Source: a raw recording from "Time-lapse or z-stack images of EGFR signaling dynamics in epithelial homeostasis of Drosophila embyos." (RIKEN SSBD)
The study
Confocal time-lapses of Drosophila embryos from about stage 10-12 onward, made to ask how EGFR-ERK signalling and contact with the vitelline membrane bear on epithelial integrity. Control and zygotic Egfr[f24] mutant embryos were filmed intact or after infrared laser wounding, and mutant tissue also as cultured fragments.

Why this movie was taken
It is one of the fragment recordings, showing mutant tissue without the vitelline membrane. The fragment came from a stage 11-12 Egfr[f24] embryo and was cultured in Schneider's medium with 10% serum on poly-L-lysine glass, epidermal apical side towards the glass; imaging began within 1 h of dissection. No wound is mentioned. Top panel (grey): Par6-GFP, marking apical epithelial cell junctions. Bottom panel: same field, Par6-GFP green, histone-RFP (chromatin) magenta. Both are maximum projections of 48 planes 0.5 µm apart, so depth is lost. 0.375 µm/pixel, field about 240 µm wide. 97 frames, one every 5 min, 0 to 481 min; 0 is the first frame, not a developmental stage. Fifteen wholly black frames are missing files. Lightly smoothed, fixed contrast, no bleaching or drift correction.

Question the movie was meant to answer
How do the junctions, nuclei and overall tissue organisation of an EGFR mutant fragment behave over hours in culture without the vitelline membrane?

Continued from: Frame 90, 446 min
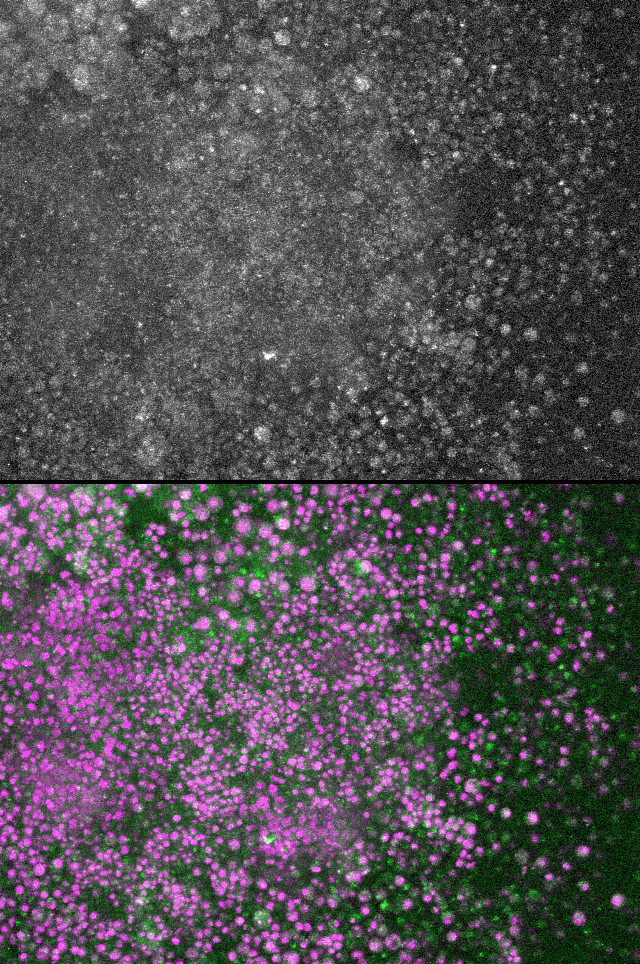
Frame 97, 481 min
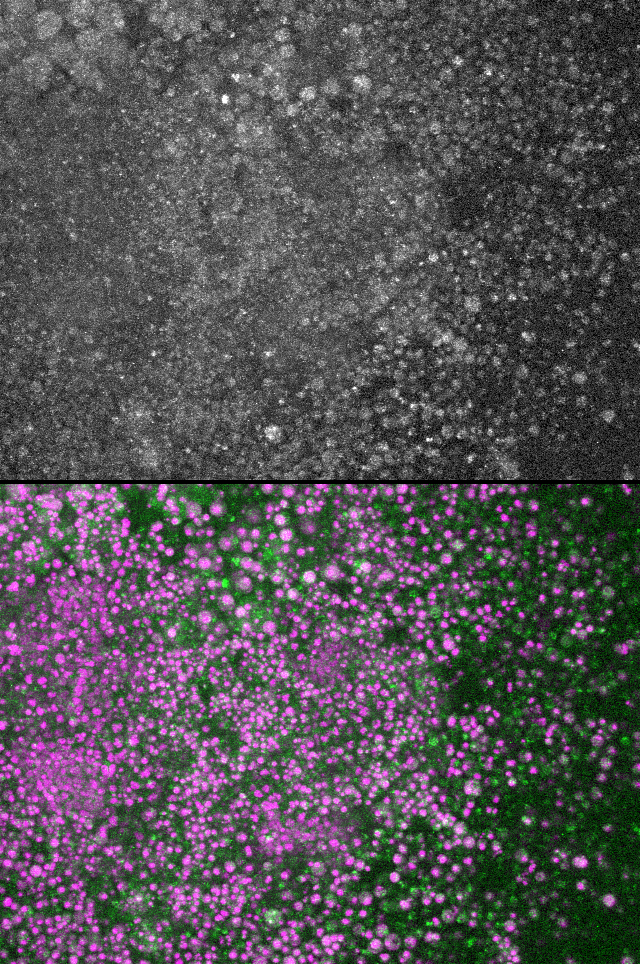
The mutant fragment ends the recording as a nearly static carpet of rounded cells, and it is still losing the last concentrated Par6. The compact spot in the broader lobe stays bright until about 456 min, then shrinks and dims to a small speck by 481 min. Breakdown of an aggregate or junction fragment, or sinking out of depth, would both fit; growth of a new belt would not. Small Par6-positive bodies brighten among the larger cells near the yolk around 476 min, but they form no borders and are probably mobile fragments or debris.

The hazy histone patches remain, and nuclei blur further in the opposite lobe, while most others stay compact and round. The outer clearing also persists, so spreading has not resumed.

Over eight hours this fragment lost its visible epithelial organisation without recovering it. Part of that loss is probably concealment, since a sister mutant fragment filmed in depth keeps a Par6-lined epithelium below its rounded cells for hours. How much reflects EGFR loss, membrane removal or culture damage, and how many cells survive, remains unresolved without controls and a viability marker.

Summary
An embryonic epidermis holds together through apical belts of adherens junctions under actomyosin tension; Par6 marks these borders. In other work, EGFR signalling keeps epidermal cells alive by repressing hid (PMC6231689). Here an Egfr mutant fragment, freed from the vitelline membrane, begins as scalloped tissue with continuous Par6 networks (0 min). Within 35 min its bulges flatten, outer borders fade, and rounded cells with compact nuclei appear at the margins and in a patch over the sheet. By 75 min Par6 is concentrated in two islands, one drawn around a star-like focus, while rounded cells surround them. The bridge between the islands thins and is lost by about 125 min; the last open mesh fades by about 140 min beside a Par6 streak that peaks near 145 min, and almost no borders remain at 160 min. The rounded cells spread into a carpet that covers about 80% of the field by 190 min and then changes little. A small Par6 cluster reappears from about 320 min, peaks near 381 min and fades by 446 min. No network re-forms by 481 min. A sister fragment filmed in depth shows rounded cells lying on the apical, glass-facing side of a Par6-lined sheet that has moved away from the glass. Shedding and burial therefore probably explain much of the loss, with constriction, folding and junction disassembly contributing.

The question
The movie answers partly. It shows clearly that visible tissue organisation is lost: Par6 networks at 0 min shrink to two islands by 75 min, are nearly absent at 160 min and have not recovered at 301 or 481 min. Nuclei pass from a patterned tissue to a carpet of mostly compact, round nuclei with hazy patches and scattered cells outside. Projection discards depth, so this movie alone cannot separate junction disassembly from burial; the sister fragment's depth section supports burial. Neither shows how many cells die or which are epidermal. Without a control fragment or a matched mutant with its membrane, the collapse cannot be assigned to EGFR loss, membrane removal or culture.

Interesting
1. Par6 borders converge on a star-like focus before vanishing (55-110 min), and fragments along the opposite mesh's edge later join into a streak (110-145 min). Contractile tension may drive the gathering; moderately sure of the gathering, unsure of its cause. Test with myosin imaging, laser cuts and ROCK inhibition, keeping the full z-stacks.

2. Rounded cells come to occupy far more area than the starting fragment, and replace the network in view by 160 min. Some probably leave the epithelium apically, because one patch begins within the sheet's outline at 20-25 min and the sister fragment shows single rounded cells on its apical side; others could be internal cells escaping through cut edges. Sure of the spread, moderately sure of some apical loss, unsure of the proportions. Test with epidermal, mesodermal and haemocyte lineage labels plus caspase and viability reporters.

3. A Par6 cluster reappears as nearby hazy histone signal sharpens (320-371 min), then fades. Buried tissue may have briefly resurfaced, though reassembly or debris remains possible; low to moderate confidence. Test with z-resolved imaging, E-cadherin co-labelling and photoconverted Par6 to separate old from new protein.

